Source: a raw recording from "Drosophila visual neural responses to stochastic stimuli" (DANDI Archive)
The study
The authors image neurons of the motion-detection circuit in the optic lobe of living fruit flies during visual stimulation. They alter ion channel expression in single cell types to ask how the timing of excitatory and inhibitory inputs sets the speed tuning of motion detection. Mi1 is a medulla neuron that excites T4, the direction-selective cell for light edges.

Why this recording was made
It is one of many in the collection, from a female control fly with no manipulation listed (Mi1_GC6f), for comparison with flies whose Mi1 potassium channels are altered. It was not chosen for what it shows and may be uneventful. Single panel: two-photon fluorescence (930 nm) of GCaMP6f in Mi1, brighter when calcium rises. The clip runs 0 to 59.69 s, 195 frames about 0.31 s apart, each averaging 4 raw frames at a stated 13 Hz (the series header says 3 Hz, taken to be an error), so faster changes are blurred. It is an excerpt (raw frames 7241-8020 of 11576). The stimulus and its timing in this clip are not stored. Stripes or uniform flicker are probably stray stimulus light. Stored frames appear motion-corrected, which can leave black margins and jumps; no bleaching correction was made. Contrast is fixed; scale and orientation are unknown.

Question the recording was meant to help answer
How does calcium in Mi1 neurons of a control fly change over time during a visual stimulus session?

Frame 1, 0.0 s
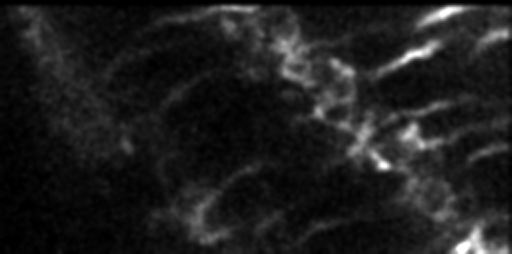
Mi1 neurons repeat once per visual column across the medulla, so each cell reports brightness at one point in the fly's view. Known work shows that photoreceptors signal through lamina neurons, chiefly L1, whose glutamate inhibits Mi1. When light increases, L1 releases less glutamate, Mi1 depolarizes, and calcium enters through voltage-gated channels. Mi1 then releases acetylcholine onto T4 dendrites in layer M10, where the timing of this excitation relative to inhibition helps set speed tuning. Mi1 potassium channels should shape how quickly that voltage rises and decays; this control fly provides the unaltered baseline.

Here the labelled Mi1 processes form a strong diagonal band of ring-like, branching arbors, with slender neurites running roughly across the layers on one side and fainter curved neurites leading to weaker terminals on the other. This fits Mi1's known layered arbors, in M1, M5 and M9–10, joined by columnar trunks, but the orientation is unknown, so I cannot name each layer securely. GCaMP6f is brightest in a few trunks and arbor knots and dim in the far band. A single frame cannot separate calcium from differences in expression, process thickness or focal plane, so whether these cells are active or resting must come from later changes.

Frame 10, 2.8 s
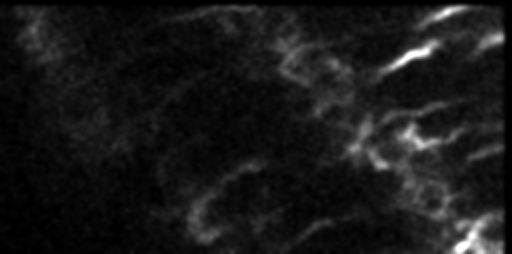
Calcium probably falls in much of the Mi1 array while a few columns hold. By 2.8 s GCaMP6f drops by 40–50% in the arbor rings and the upper neurite and by about a quarter in the weak terminal band beyond; the lower curved neurite loses less. The near-edge trunk falls by about a third after 1.8 s, whereas the long trunk near the upper rings and its outer neighbour stay bright and the far-end cluster, farther along the band, does not dim. The loss is uneven in time: the upper arbors fade by 1.2 s, recover at 1.5–1.8 s, and are dimmest at 2.8 s.

One column also makes a brief transient of its own: the ring beside the far-end cluster and the thick trunk leading toward it brighten together at 0.6–0.9 s, the trunk by about 1.8-fold, and fall back by 1.8 s.

A light decrement, or the end of an increment, could cause the wider fall: L1 would release more glutamate, Mi1 would hyperpolarize and its calcium channels would close. Calcium clearance and GCaMP6f decay usually take well under a few seconds, so such a slow decline would need a lasting fall in drive, or adaptation. The differences between neighbours argue against uniform bleaching, though near-saturated trunks could hide modest losses and a small focal shift could add to the dimming.

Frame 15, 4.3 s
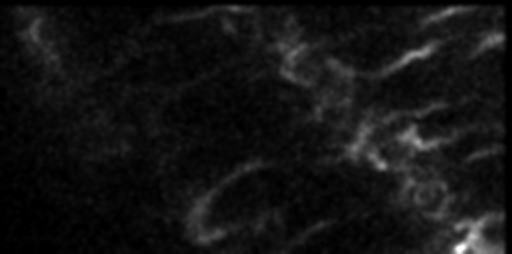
Calcium probably now falls in the Mi1 trunks as well as the arbors, at different times in each trunk. The near-edge trunk, already falling since 1.8 s, loses another half by 4.3 s. The long trunk, so far the steadiest, still holds at 3.1 s, drops by a third by 3.4 s, then declines more slowly to 4.3 s. Its outer neighbour stays bright until about 3.7 s and fades later, while the arbor knot beside the rings weakens by about a third and the curved neurites beyond the band change little.

Loss of depolarizing drive would close voltage-gated calcium channels, leaving pumps and exchangers to clear the calcium; a fall over about a second fits that clearance plus GCaMP6f decay. The staggered timing may mean that different columns lose drive at different moments, as expected if each samples its own point in view.

The trunk keeps its outline and place as it dims, which favours calcium over lateral movement, though a small axial shift remains possible. Bleaching should not produce such an abrupt, uneven drop.

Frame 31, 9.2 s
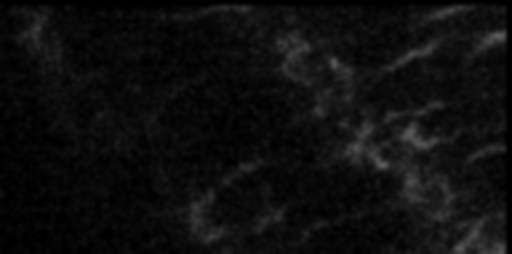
Calcium probably falls at different moments in different Mi1 columns, continuing the staggered loss of drive. The far-end cluster, the brightest arbors, stays high until about 6.2 s, drops to less than half by 7.7 s, and is dimmer still at 9.2 s. The arbor knot a few columns away and the outer trunk dip sharply at 6.8 s, regain signal at 7.7 s, then fade again. If that rebound is calcium, L1 inhibition of these cells may have eased briefly while the cluster lost excitation, as expected if each column follows its own point in view.

The long and near-edge trunks roughly halve and the arbor rings lose a quarter to a third, which continues the earlier fall and probably reflects lower drive. Several unrelated processes dip together around 6.8 s, as the cluster changes shape and the tissue shifts slightly, so movement probably deepens that dip and exaggerates the rebound. It does not explain the cluster's decline, which continues for over a second after the others recover. Without stimulus timing, I cannot call these visual responses.

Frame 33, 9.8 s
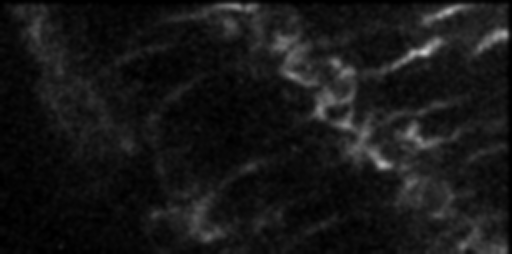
Calcium probably rises across most Mi1 columns at once, unlike the staggered falls before. Little changes until 9.5 s. By 9.8 s GCaMP6f has more than doubled since 9.2 s in the upper and middle arbor rings, the long and near-edge trunks, the upper neurite and the terminal band beyond, and it roughly trebles in the small mid-band ring. A shared light increment could do this: L1 would release less glutamate, Mi1 would depolarize and its calcium channels would open, and GCaMP6f can rise within one 0.31 s step.

The knot beside the band gains about half, while the far-end cluster and the thick trunk near it have barely begun to rise, so the drive is shared but not uniform, or reaches these columns later.

Rings and neurite segments become easier to see, but the same rings and neurites are present in the preceding dim frames, and the long trunk keeps its width as it brightens. Refocusing is therefore unlikely to be the main cause, though a small axial shift cannot be excluded. The recovery also means that bleaching cannot explain most of the earlier dimming.

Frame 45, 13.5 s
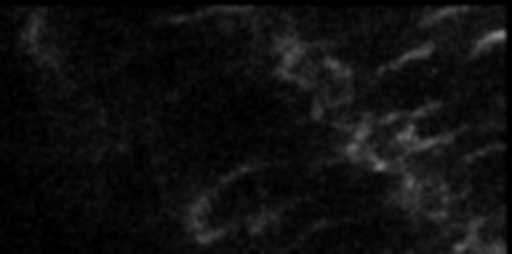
The shared rise in Mi1 calcium reaches its peak and then decays, quickly in the arbors and more slowly in the trunks. By 10.5 s GCaMP6f is high in the upper rings and trunks, and the ring beside the far-end cluster and the thick trunk leading to it brighten together. The cluster follows, doubling by 10.5–10.8 s. The small mid-band ring is already falling by 10.5 s, and the ring by the cluster with its trunk falls by 11.1 s. The long trunk peaks at 10.8 s and declines over about two seconds, the near-edge trunk stays bright to 11.7 s, and the outer trunk holds until 12.9 s before it drops. By 13.5 s most arbors and trunks are dim.

An increment that eases L1 inhibition could produce this. In other flies shown long full-field flashes, Mi1 GCaMP6f rises transiently and decays to a plateau within 2 s (PMC6845231), so adaptation could account for the early fall and the end of the increment for the rest. The slower trunks may belong to columns driven longer.

The cluster's return shows that its earlier darkening was reversible, not bleaching. The lower curved neurite stays visible throughout, so there is no sign of a large change in focal plane.

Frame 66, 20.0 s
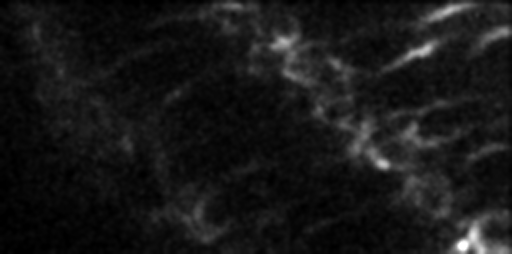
One Mi1 column probably fires a brief calcium transient of its own, the best evidence so far for a cell-specific signal. From 18.8 s the ring beside the far-end cluster and the thick trunk leading toward it brighten sharply together; at 19.1 s the trunk is more than five times and the ring about twice its earlier level, while neighbouring arbors and trunks stay dim. Both have fallen back by about 19.7–20.0 s. They also rose together at 0.9 and 10.5 s, so they are probably parts of one Mi1 neuron, whose depolarization would open calcium channels along its length. A focal shift or stray light should not single them out.

The far-end cluster rises and falls separately, bright at 14.8 s and again at 16.6–16.9 s and weaker at 15.7 and 17.8 s, so adjacent columns keep their own timing, as expected if each sees a different point.

From 19.7 s the cluster, the upper arbors and trunks, the mid-band knot and the terminal band brighten together, and most have about doubled by 20.0 s. This is the second array-wide rise, about ten seconds after the one at 9.8 s. A shared increment easing L1 inhibition could drive both. The rings and neurites that appear are also present, dimmer, before the rise, so refocusing is not needed to explain it.

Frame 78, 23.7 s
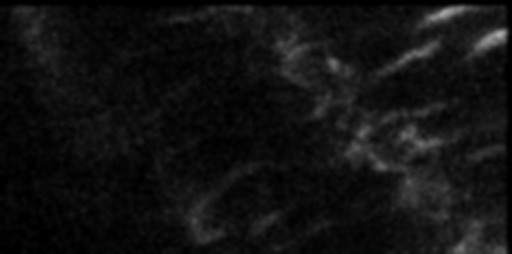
The second shared rise peaks and then drains from much of the Mi1 array, again at different times in different columns. GCaMP6f in the long trunk jumps by 20.3 s, holds to 21.2 s, then declines steadily to 23.7 s, while the outer trunk is brightest at 22.2 s and stays bright. The near-edge trunk fades from 21.8 s but rebounds briefly at 23.4 s. The small and middle arbor rings peak at 20.3 s, fall within a second, and rise again at 21.8 s before fading. The far-end cluster, still strong at 21.2 s, drops by 21.8 s and is dim by 22.5 s; the mid-band knot fades more gradually.

The cluster's quick fall fits closed calcium channels followed by clearance and sensor decay. The long trunk's decline over more than two seconds is slower than these usually allow, so its excitation probably tapers or adapts. The outlasting neighbour argues against a uniform loss of light or bleaching.

The rings lose definition as they dim, but their average structure at 22–24 s is as fine as at the peak and the long trunk keeps its width, so the fade is mostly a loss of signal.

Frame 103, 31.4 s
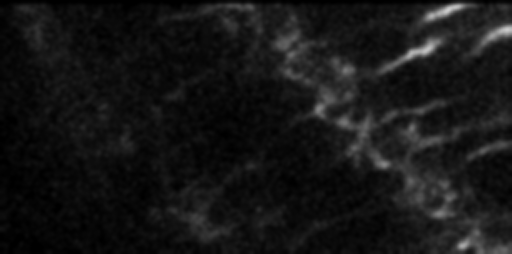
Mi1 columns first gain and lose calcium separately, then most begin to rise together. The long trunk stays weak until 28.9 s, and the outer trunk, still bright at 24.9 s, drops by 26.2 s. At 27.1 s the mid-band knots and thin trunk brighten briefly. With most of the array dim, the far-end cluster then nearly trebles within about half a second and stays high from 27.4 to 29.5 s. It drops at 29.8–30.5 s, just as the near-edge and outer trunks recover. If L1 inhibition eases column by column, each Mi1 would depolarize and admit calcium according to its own point in view, which could produce this exchange. Bleaching or a uniform change in illumination cannot make neighbours move oppositely.

The rise at 29.8 s also includes the terminal band, upper arbors and upper neurite, about ten seconds after the array-wide rise at 19.7–20.0 s. It builds in two steps here: the trunks lead at 29.8 s, and the middle and small rings jump at 31.4 s, when the long trunk is still climbing. A third rise at nearly the same interval suggests a common repeating drive, probably the stimulus. Tissue movement may add to some changes, but the long trunk brightens without changing its width.

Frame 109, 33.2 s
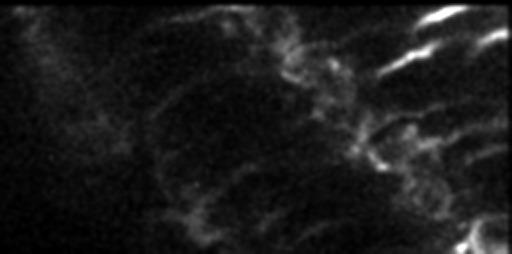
Calcium rises again in the Mi1 cell or cells of the far-end cluster while the upper trunks stay high, so these columns are now active together. GCaMP6f in the cluster climbs over about 0.6 s to 32.0 s and stays strong to 33.2 s. The long trunk brightens further to about 32.3 s and then holds, and the near-edge and outer trunks keep climbing to 33.2 s. Calcium clearance and sensor decay should empty a brief transient sooner, so depolarization probably continues, as if L1 inhibition of these columns stays low. The exchange between cluster and trunks seen just before therefore looks like passing timing rather than a fixed antagonism.

The small and middle rings reach a sharp peak at 31.7 s and then lose a fifth to a third, and the ring beside the cluster dims after 32.3 s, which argues against a uniform gain in light. A quick peak followed by partial decay in the rings, with maintained trunks, resembles the previous two rises and could reflect adaptation. Small movements may shape the weaker changes in the thin trunks.

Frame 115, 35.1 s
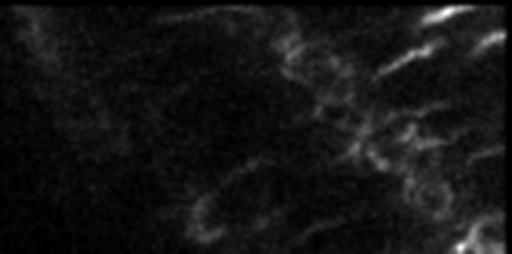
Mi1 calcium probably stays high in the upper trunks until 34.5 s, then starts to fall across much of the array. The outer trunk loses GCaMP6f signal first, by 34.8 s, the near-edge trunk begins to fall with it, and the long trunk drops mainly at 35.1 s. The upper arbors, mid-band knot and terminal band also end dimmer, and the far-end cluster weakens by about a fifth. A shared light decrement could do this: L1 would release more glutamate, Mi1 would hyperpolarize, and its calcium channels would close. The short lag between trunks could reflect when each column sees the change.

The tissue shifts slightly, and the outer trunk blurs as it dims, so movement may contribute there. The lower curved neurite looks like a clearer arc because it holds its signal while its surroundings dim, so it does not itself show a change of focus. The long trunk's drop, with its outline kept, is the better candidate for calcium, but one or two frames of decline cannot settle it.

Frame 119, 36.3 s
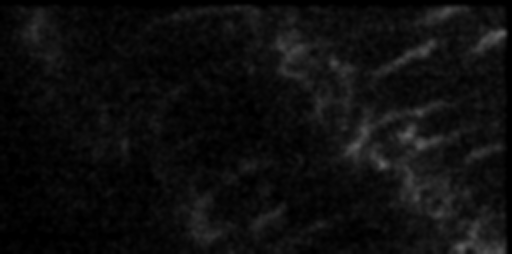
Calcium probably drains from most labelled Mi1 cells together, returning the array toward a low resting level. The long trunk loses GCaMP6f signal steadily from 35.1 to 36.3 s, ending at less than half, while keeping its outline, so its drop has become a sustained decline. The near-edge trunk fades fastest, to about a quarter; the outer trunk holds until 35.4 s before falling; and the far-end cluster loses more than half its brightness. A shared light decrement could raise L1 inhibition and close Mi1 calcium channels; a smooth fall over one to two seconds fits clearance plus sensor decay.

The thin trunk entering the mid-band arbors dims by only about a fifth, which argues against a uniform loss of signal. The lower curved neurite now fades too, a little after the trunks. The rings lose definition as they dim, but the same rings remain in place with their fine structure, so the loss is better explained by falling calcium than by the tissue leaving the focal plane.

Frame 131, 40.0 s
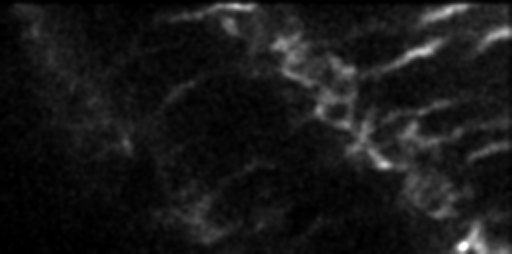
Mi1 calcium stays low across most of the array until 39.4 s, then rises in nearly all columns at once. GCaMP6f only drifts slightly downward at first. It jumps at 39.7 s and again at 40.0 s: the upper trunks and arbor rings reach about three times their low level, the far-end cluster nearly four times, and the mid-band knots and thin trunk a little under twice. A shared light increment could lower L1's glutamate release, depolarize these cells and open their calcium channels; GCaMP6f can rise this quickly.

This is the fourth array-wide rise, after those at 9.8, 19.7–20.0 and 29.8 s. An interval so close to ten seconds, shared by many columns, is hard to explain by independent cells and points to a repeating external drive, probably the visual stimulus, although its timing is not stored.

The long trunk brightens without changing its width, and the rings and neurites that become clear are already present in the dim frames, so the jump is mainly signal rather than refocusing. The earlier fade therefore still reads as calcium draining. Bleaching cannot explain a reversible loss.

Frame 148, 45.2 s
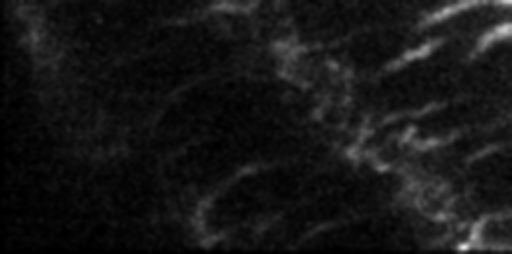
Mi1 calcium probably stays raised for about five seconds in the upper trunks, then falls, while the arbors lose signal sooner. The long trunk fluctuates but remains bright through 44.6 s; the near-edge trunk and its outer neighbour peak at 41–42 s, then decline by about a quarter but stay well above rest to 44.9 s. A lone GCaMP6f transient should decay faster, so excitation probably continues, as if L1 inhibition of these columns stays low; in other flies Mi1 keeps a plateau of calcium during long flashes (PMC6845231). By 45.2 s all three trunks are dimmer, as renewed L1 inhibition closing calcium channels could produce.

The mid-band knot gains signal by 41.5–41.8 s and stays partly raised into 43.4 s, suggesting its own timing. The far-end cluster holds to 43.1 s; the shifting tissue then carries it partly out of view, so its dip at 43.4–44.3 s is not a safe calcium reading, and it is bright again at 44.9 s.

This shift is real movement: at 43.4–44.6 s the region of the lower curved neurite is displaced relative to the arbor band. It makes the finest arbor changes in these frames unsafe, but the trunks stay bright through it, and their final drop comes after it.

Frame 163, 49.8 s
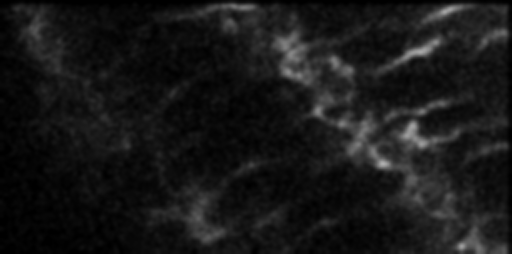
Calcium probably rises in a local group of Mi1 processes while most of the array stays low, one of the clearest cell-specific signals so far. GCaMP6f first fades across arbors, long trunk and far-end cluster by 46.2 s. By 48.3 s the mid-band knot, the adjacent knot and the thin trunk entering them brighten sharply together, to about twice their level at 47.7 s, then partly fade by 49.2 s. They keep nearly the shape they had before while the upper rings stay dim, which favours calcium over refocusing or stray light. Eased L1 inhibition of one or a few columns could depolarize these cells and open their calcium channels.

At 49.8 s the array-wide rise returns, again about ten seconds after the last one at 39.7–40.0 s. The upper arbors and small mid-band ring about double and the long trunk gains about 40% within one frame, the mid-band knot gains again, and the outer trunk and far-end cluster lag. A shared increment could produce this. That the rise keeps its interval, and brightens structures already visible when dim, makes a repeating drive more likely than tissue returning to focus.

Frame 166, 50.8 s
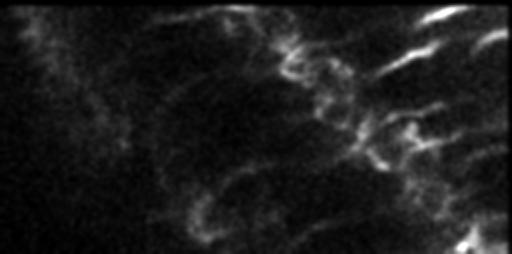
Calcium rises strongly in the upper Mi1 trunks and the far-end cluster, as the shared rise that began at 49.8 s spreads. The cluster leads, with GCaMP6f almost doubled by 50.2 s and near its strongest at 50.5 s. The near-edge trunk and the outer trunk climb through 50.5 and 50.8 s to about twice their starting level, and the long trunk makes its largest gain by 50.8 s. Eased L1 inhibition reaching these columns at slightly different moments could open their calcium channels in this order.

The mid-band columns, already active, gain less, by about a fifth to a third, and the small mid-band ring peaks at 50.2 s and then eases, so neither stray light nor a uniform gain explains the rise. The lower curved neurite brightens with the trunks and becomes a clear, longer arc, as expected if its cell is also driven. The long trunk keeps its width while it brightens, so refocusing adds little.

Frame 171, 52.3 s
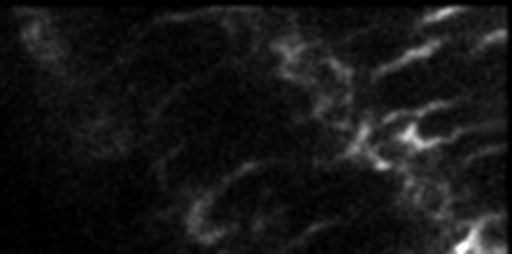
Calcium probably falls in the upper Mi1 columns while the mid-band and far-end columns stay active, so the shared rise ends unevenly. GCaMP6f in the long trunk near the upper rings and in the near-edge trunk holds through about 51.7 s, then drops by about 40% over the next two frames; the upper arbors ease slightly first and then fall with the trunks, and the outer trunk drops last, at 52.3 s. Renewed L1 inhibition of these columns could close their calcium channels, and a fall this fast fits clearance plus sensor decay. The plateau of about a second suggests excitation lasted beyond a single brief transient.

The mid-band knot instead peaks at 51.7–52.0 s and keeps its shape, its thin trunks persist, and the far-end cluster remains strong, so neither bleaching nor a uniform loss of light explains the drop. A tilt of the tissue could affect the upper region alone, but the rings and trunk stay in place as they dim, so a local loss of drive is the simpler reading.

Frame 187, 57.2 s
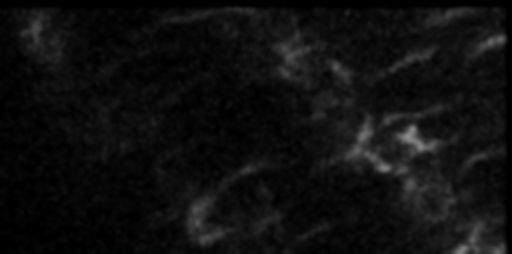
Mi1 calcium rises once more in a brief pulse shared by the upper columns, then falls across most of the array. First, single columns act alone: the ring beside the far-end cluster and its thick trunk brighten together at 52.6–52.9 s, and an upper ring at 53.2 s. GCaMP6f in the upper trunks is low by 53.8 s. The long, near-edge and outer trunks then peak together at 54.5 s, with the arbors, upper neurite and terminal band. The near-edge trunk has halved by 55.1 s; the outer trunk fades more slowly. The long trunk dips at 55.1 s and makes a second, slightly smaller peak at 55.7 s without its neighbours, so L1 inhibition of its column may have eased twice.

The far-end cluster holds through 55.7 s, weakens at 56.3 s and is dim by 57.2 s, while the mid-band knot loses less and keeps its shape. A shared light decrement could close calcium channels in these cells, and the cluster's fall within about 1.5 s fits clearance plus sensor decay.

The lower curved neurite's terminal persists through the final fade, arguing against uniform bleaching or light loss. The long trunk's unchanged width makes refocusing an unlikely cause of the pulse, though slight tilt remains possible.

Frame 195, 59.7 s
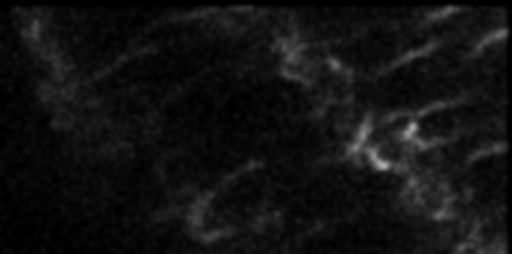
Mi1 calcium probably stays low across most of the array, with a small local rise in the mid-band and a new shared rise at the very end. The segment bordering the mid-band ring brightens at 58.5 s and stays fairly bright at 58.8 s, while the knot across from it is no brighter than at 57.2 s and the upper arbors stay dim. Eased L1 inhibition of one column could open its calcium channels in this way, but the gain is modest. The far-end cluster fades further, as if its columns still lack excitation.

The mid-band dims by 59.4 s, when the upper neurite and the terminal band it reaches begin to brighten. At 59.7 s both knots, the upper trunks and arbors, the thin mid-band trunk and the ring by the cluster all gain, while the cluster does not. One frame could not establish a rise alone, but it comes about ten seconds after the one at 49.8 s, where a sixth would be expected.

Across the clip, array-wide rises begin near 9.8, 19.7, 29.8, 39.7, 49.8 and 59.7 s. Mi1 cells thus probably follow a repeating common drive, and single columns add transients of their own. The spacing suggests visual responses, but the stimulus record is missing.

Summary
Each Mi1 neuron serves one visual column. From other work, a light increase reduces L1's inhibitory glutamate release, so Mi1 depolarizes, calcium enters, and acetylcholine release excites T4. In this control fly, GCaMP6f signal rose across most of the array about every ten seconds, beginning near 9.8, 19.7, 29.8, 39.7 and 49.8 s, with a last rise starting at 59.7 s. Each rise about doubled or trebled the signal in arbors and trunks and drained, unevenly, over the next three to six seconds. The small mid-band ring often peaked first and decayed within a second, while the upper trunks held longer, to 34.5 s in the third cycle and about 45 s in the fourth. Between and within these rises single columns acted alone: a ring and its trunk at 0.9, 10.5, 19.1 and 52.9 s; the far-end cluster at 14.8, 16.9 and 27.4–29.5 s; the mid-band knots at 48.3 s; and the long trunk at 55.7 s. Clear tissue displacement occurred at 43.4–44.6 s.

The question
The movie answers this largely. Mi1 calcium follows a shared cycle of about ten seconds, with column-specific transients of about one to a few seconds on top. Most regions rise and fall together, and a ten-second rhythm accounts for roughly half or more of their variation; the far-end cluster follows it least. The cycle is probably set by the stimulus, not by the cells: an earlier clip from this fly and a clip from another control fly rise at the same point of a 130-raw-frame (10 s) cycle, though a third control does not do so clearly and one slowpoke-RNAi fly hardly varies. Refocusing is not the main cause, because the long trunk keeps its width and the rings their fine structure while signal changes two- to fourfold. Bleaching is minor, since dim levels hardly change over the minute. The movie cannot give response latency, speed tuning or any effect of potassium channels: stimulus timing is missing and faster events are averaged.

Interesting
1. Each cycle could be one bright or active stimulus period followed by a dark, grey or still one. In other flies shown 5 s full-field flashes, Mi1 GCaMP6f peaks and decays to a plateau within 2 s (PMC6845231), much like the rings and trunks here. Confidence is high for the cycle, moderate for a stimulus cause, low for which stimulus. The stimulus log, or the same fly filmed in constant light, would test it.

2. Trunks and arbors may carry different calcium signals. At 33.2 s the upper trunks are about as bright as at 0.0 s while the arbor rings are about a quarter dimmer, and the small ring decays soonest after most rises. Channels, clearance or the mix of columns in view could differ. Confidence is low. Volumetric imaging of single Mi1 cells with a calcium-insensitive red marker would test this.

3. Some columns fire strongly while the rest of the array is low, as at 19.1, 27.4–29.5 and 48.3 s. Local contrast in a patterned stimulus, or input beyond L1 such as inhibition from C2, which restrains Mi1's light responses in other flies (PMC13211874), could cause this. Confidence is high that the signals are local, low on the cause. Mapping each cell's receptive field with noise of known timing would separate these.

